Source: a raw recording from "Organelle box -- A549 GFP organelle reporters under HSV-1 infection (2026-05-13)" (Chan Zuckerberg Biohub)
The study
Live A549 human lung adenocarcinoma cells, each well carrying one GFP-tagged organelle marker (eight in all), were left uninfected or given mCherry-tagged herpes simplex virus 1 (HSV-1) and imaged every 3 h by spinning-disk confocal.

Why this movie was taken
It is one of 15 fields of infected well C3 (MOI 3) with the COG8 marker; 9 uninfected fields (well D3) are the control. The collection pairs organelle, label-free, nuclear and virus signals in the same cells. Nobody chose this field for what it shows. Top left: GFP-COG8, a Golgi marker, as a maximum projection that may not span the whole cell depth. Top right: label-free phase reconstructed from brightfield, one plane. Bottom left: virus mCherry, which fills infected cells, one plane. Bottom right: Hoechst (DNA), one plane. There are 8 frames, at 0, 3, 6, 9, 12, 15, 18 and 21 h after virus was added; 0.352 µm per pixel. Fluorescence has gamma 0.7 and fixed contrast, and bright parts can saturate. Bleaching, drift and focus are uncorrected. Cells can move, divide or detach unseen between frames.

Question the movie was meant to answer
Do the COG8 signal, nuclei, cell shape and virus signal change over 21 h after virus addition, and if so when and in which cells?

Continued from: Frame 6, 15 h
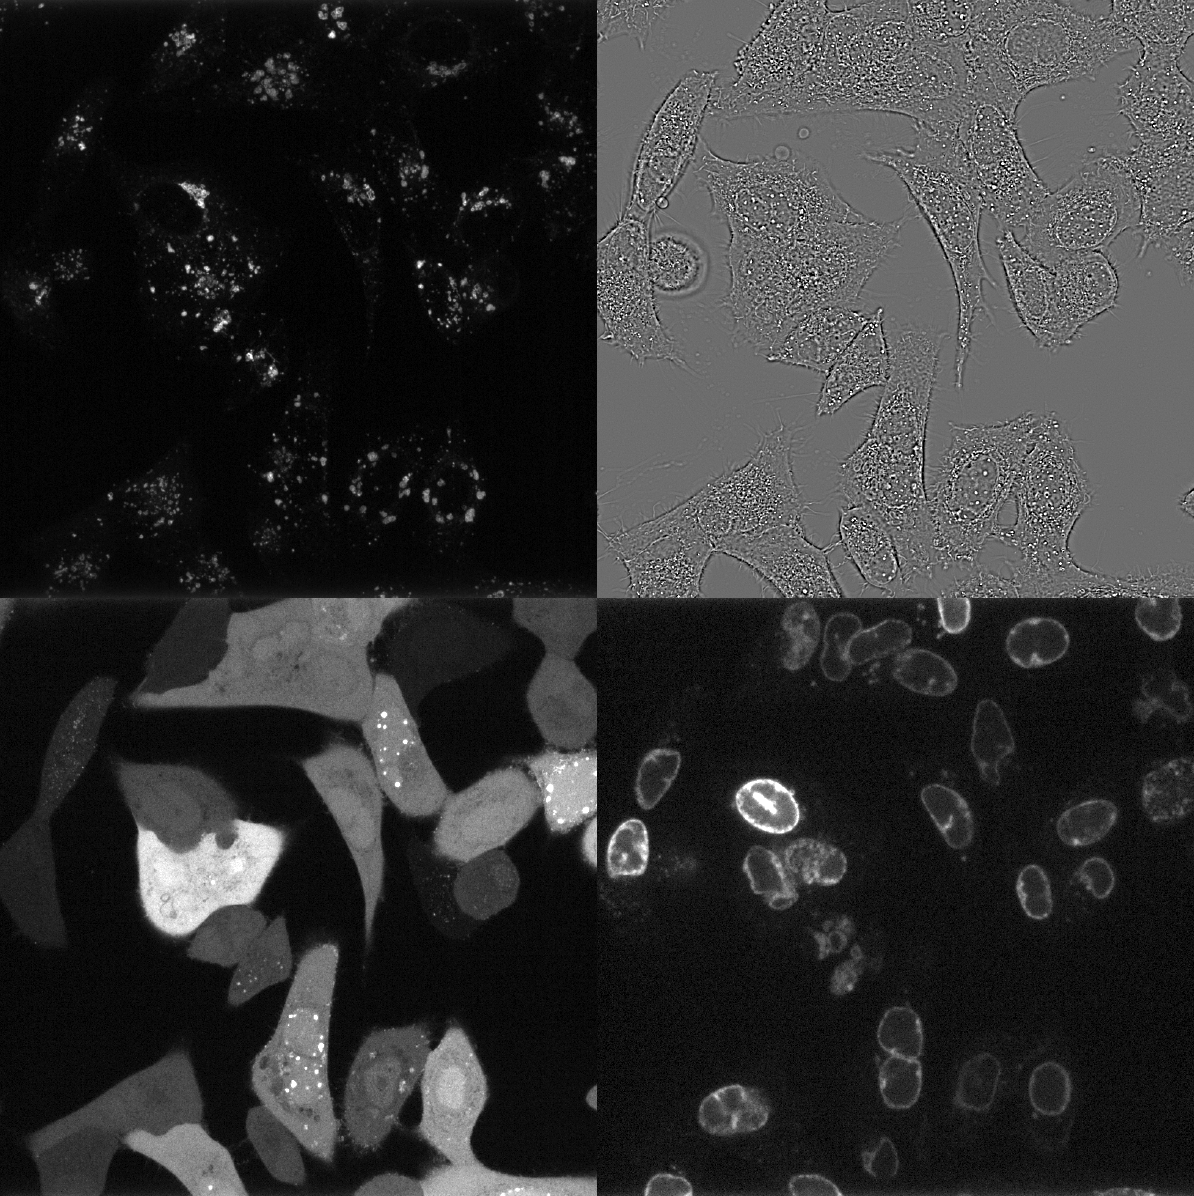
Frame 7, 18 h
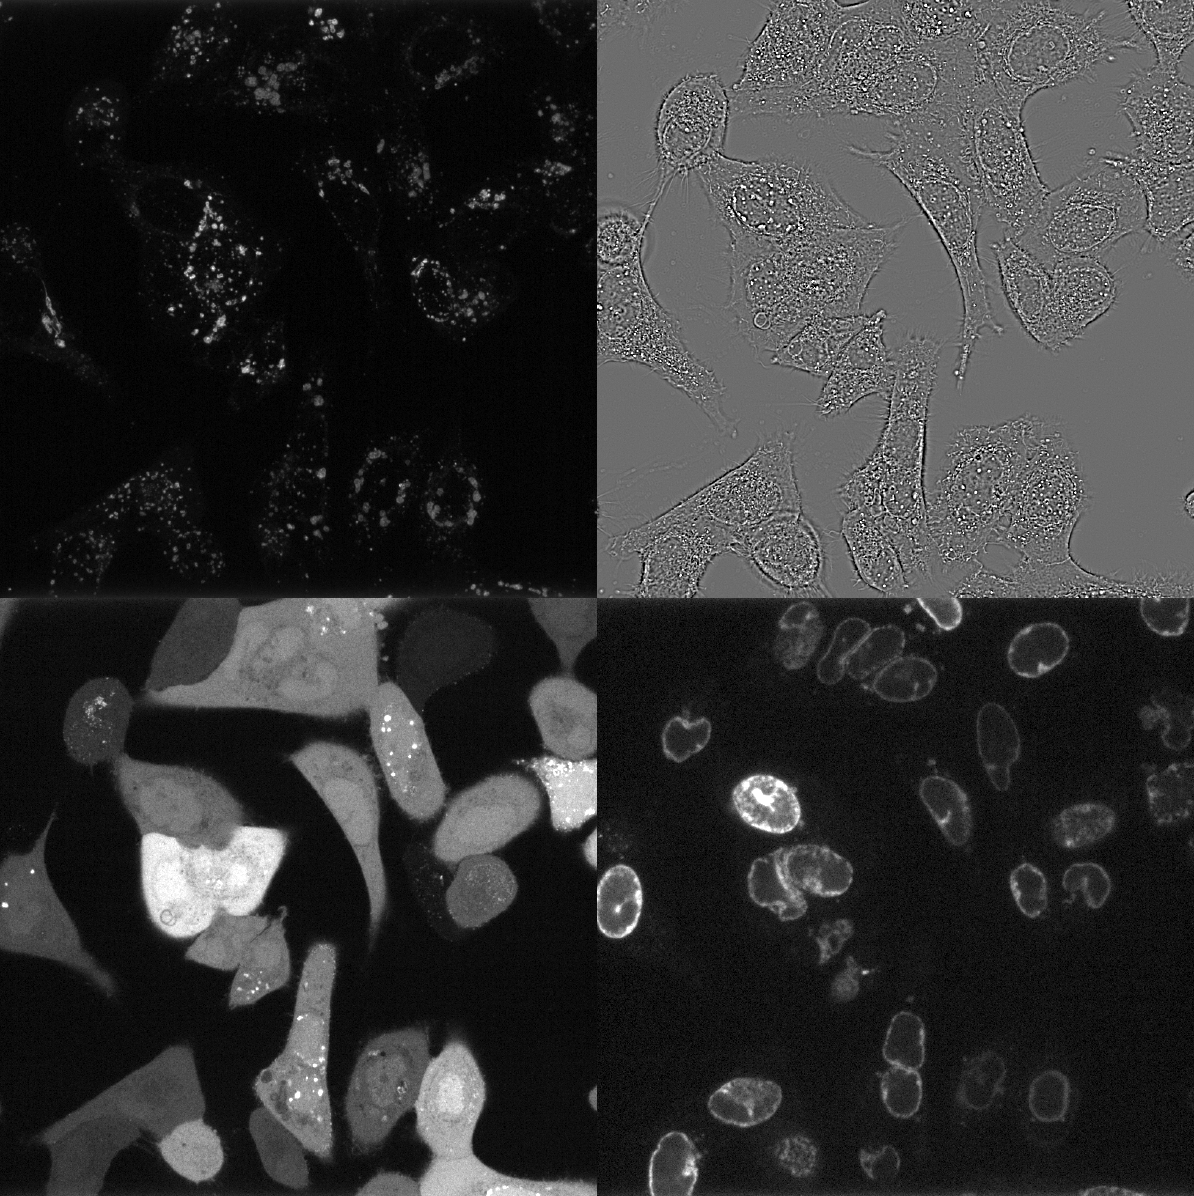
The infection is now drawing in cells that had stayed attached and spread. A bright lower-left cell that was spread at 15 h has drawn into a ball, and the weakly positive spindle cell at far left has retracted into an oval on thin fibres, with an indented nucleus and scattered COG8. Weakening adhesion could explain both; in other work HSV-1 proteins act at focal adhesions and affect how fast infected cells round up (PMC5215335). A reversible retraction is equally possible, and most bright cells stay spread, so reporter level does not predict rounding.

The central cell's upper neighbour has now lost its compact Golgi: COG8 lies in puncta along its nucleus, so dispersal followed nuclear change here. Its chromatin keeps the rim and central bar, with mottled flecks now between them, which may be a different focal plane.

The attached far-left cell is brighter, with rimmed chromatin, yet its COG8 forms an elongated streak. This keeps Golgi breakup variable. Several other cells show mCherry brighter over their nuclei than in cytoplasm, suggesting nuclear reporter accumulation.

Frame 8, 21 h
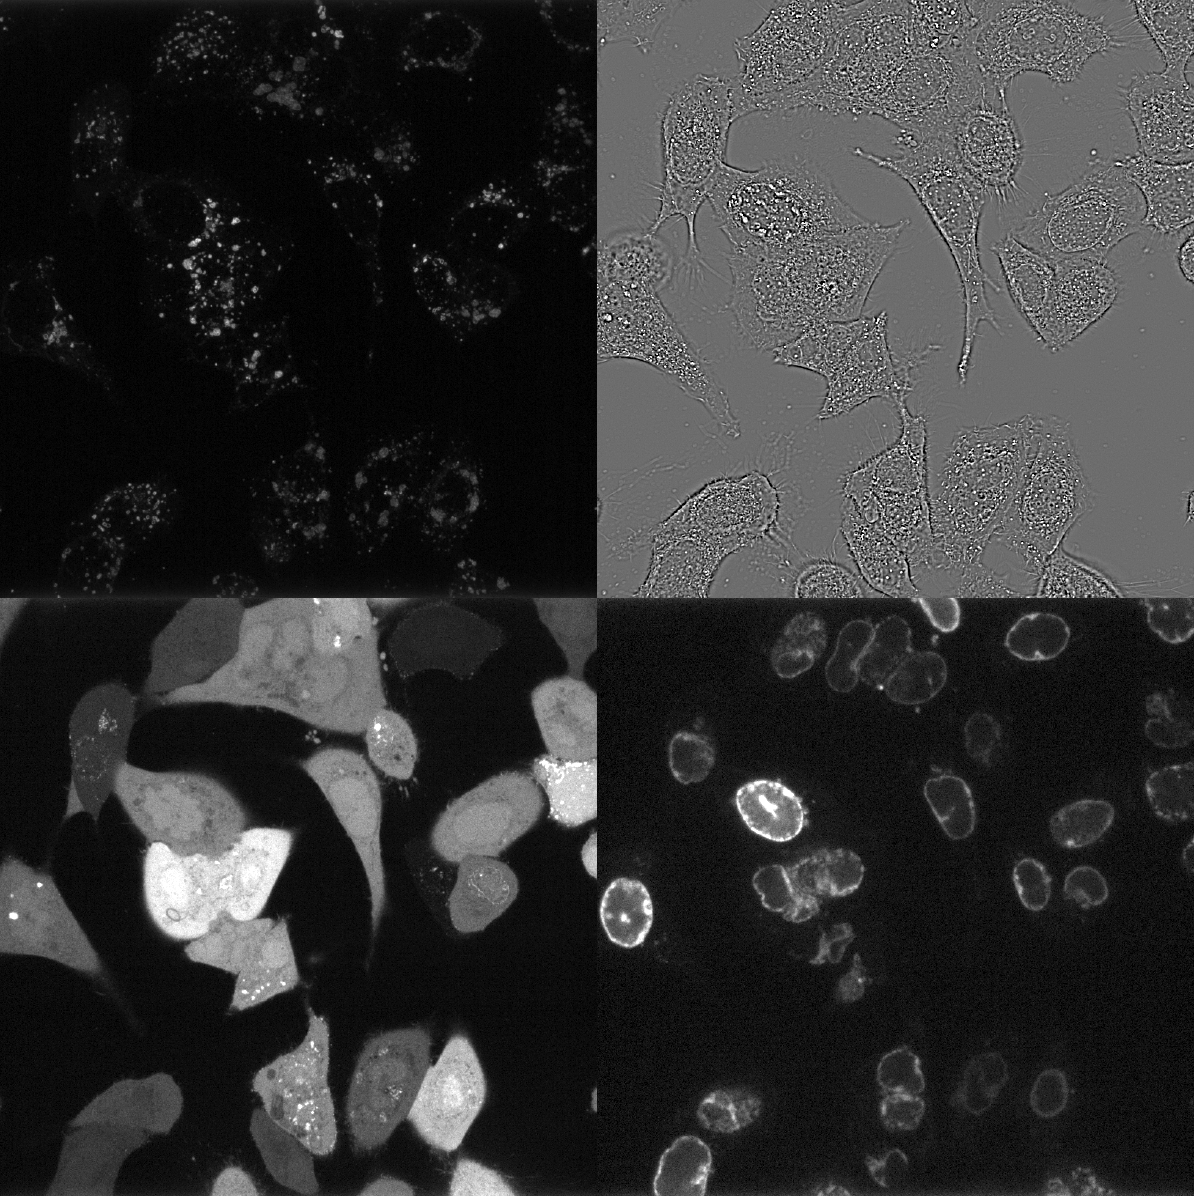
By 21 h, infection leaves more cells retracting while a few may be joining. The upper-middle cell with nuclear mCherry puncta has shrunk from a long shape to an oval with short fibres and a smaller nucleus, the lower two-nucleus cell has pulled in its long arm, and the angular lower-left cell has drawn into an oval. Retraction is not one-way, however: at far left, the cell that had become oval has elongated again and its nucleus has lost its indentation.

The two small cells below the central cell, still parted by a notch and a visible border at 18 h, now share one angular outline around two nuclei. They may have fused through viral glycoproteins, but their virus mCherry has matched since they appeared, as expected of sisters, and the bright puncta stay on one side, so even reporter is not evidence of mixing here. The central cell still keeps a sharp step against its upper neighbour.

The far-left COG8 streak has partly broken into puncta, which stay clustered beside the nucleus, another late Golgi breakup. The central cell's upper neighbour keeps rimmed chromatin with a central bar, and its nuclear mCherry is now patchy.

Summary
HSV-1 copies its DNA in the nucleus and later uses trans-Golgi and endosomal membranes for assembly, so both compartments can be remodelled. At 0 h the A549 cells have textured nuclei and mostly compact or crescent-shaped COG8-marked Golgi. One cell is probably in prophase, with a normally split Golgi. Virus mCherry is absent at 0 h and a bare trace in one lower-right cell at 3 h. It appears in several cells at 6 h, in most by 9–12 h and in nearly all attached cells by 15 h. Chromatin moves to the nuclear rim, probably displaced by replication compartments, and COG8 breaks into beads, then scattered puncta: large Golgi pieces (above 25 µm²) hold 93% of detected COG8 area at 0 h, 63% at 9 h, 25% at 15 h and 9% at 21 h. The brightest cell at 6 h shows both changes. The central cell's upper neighbour shows rimmed chromatin at 15 h while COG8 is still compact, and loses that compact Golgi by 18 h. Several cells have retracted by 21 h, yet most remain attached.

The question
Yes, with limits on cause and order. COG8, nuclei and virus signal all change, cell by cell. The lower-right cell shows it first, with clumped COG8 and trace reporter at 3 h and a rimmed nucleus at 6 h; most others follow at 9–15 h, and the attached far-left cell's Golgi is among the last, at 18–21 h. Three uninfected fields from another well show none of this: no mCherry, large Golgi pieces still 86–91% of COG8 area at 21 h, and, in the one field scored for it, no nucleus with the clear rim seen here. Cell shape also differs. Coverage drops at 6 h here and in two other infected fields, but rises in the uninfected ones, and the gaps persist to 21 h although some cells spread again. Retraction at 6 h includes reporter-negative cells, and late rounding does not follow reporter level. The link to infection is therefore strong, but it compares one infected with one uninfected well, and 3 h gaps limit any ordering. Total COG8 falls to 39% of its start against 77–100% in uninfected fields, but those gain cells; per nucleus COG8 falls in both, so bleaching or dilution may explain much of the dimming.

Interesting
1. Reporter level is a poor guide to organelle damage. The left cell of the pair right of centre and a large upper-right cell stay faint to 21 h, yet have rimmed nuclei and dispersed COG8. Late gene expression or the reporter may be limited there. Fairly sure of the mismatch; stain for ICP4, ICP8 and a late glycoprotein in the same cells.

2. Infected cells may fuse. The central cell has shared even mCherry between two nuclear clusters since 9 h, and a large upper cell goes from two nuclei at 9 h to three at 12 h. The small pair joined at 21 h is weaker evidence, because its mCherry always matched. Multinucleate cells also occur uninfected, and one central cluster probably descends from the abnormal mitotic nucleus, so failed division may contribute. Moderately sure for the central cell; mix cells carrying two dyes, image every 10 minutes and block gB or gD.

3. Cells retract at 6 h, before most show reporter, and uninfected cells do not. This favours an early viral effect on adhesion over handling stress common to both wells. Which viral step is responsible is unknown; compare mock and UV-inactivated virus with frequent imaging and adhesion markers.

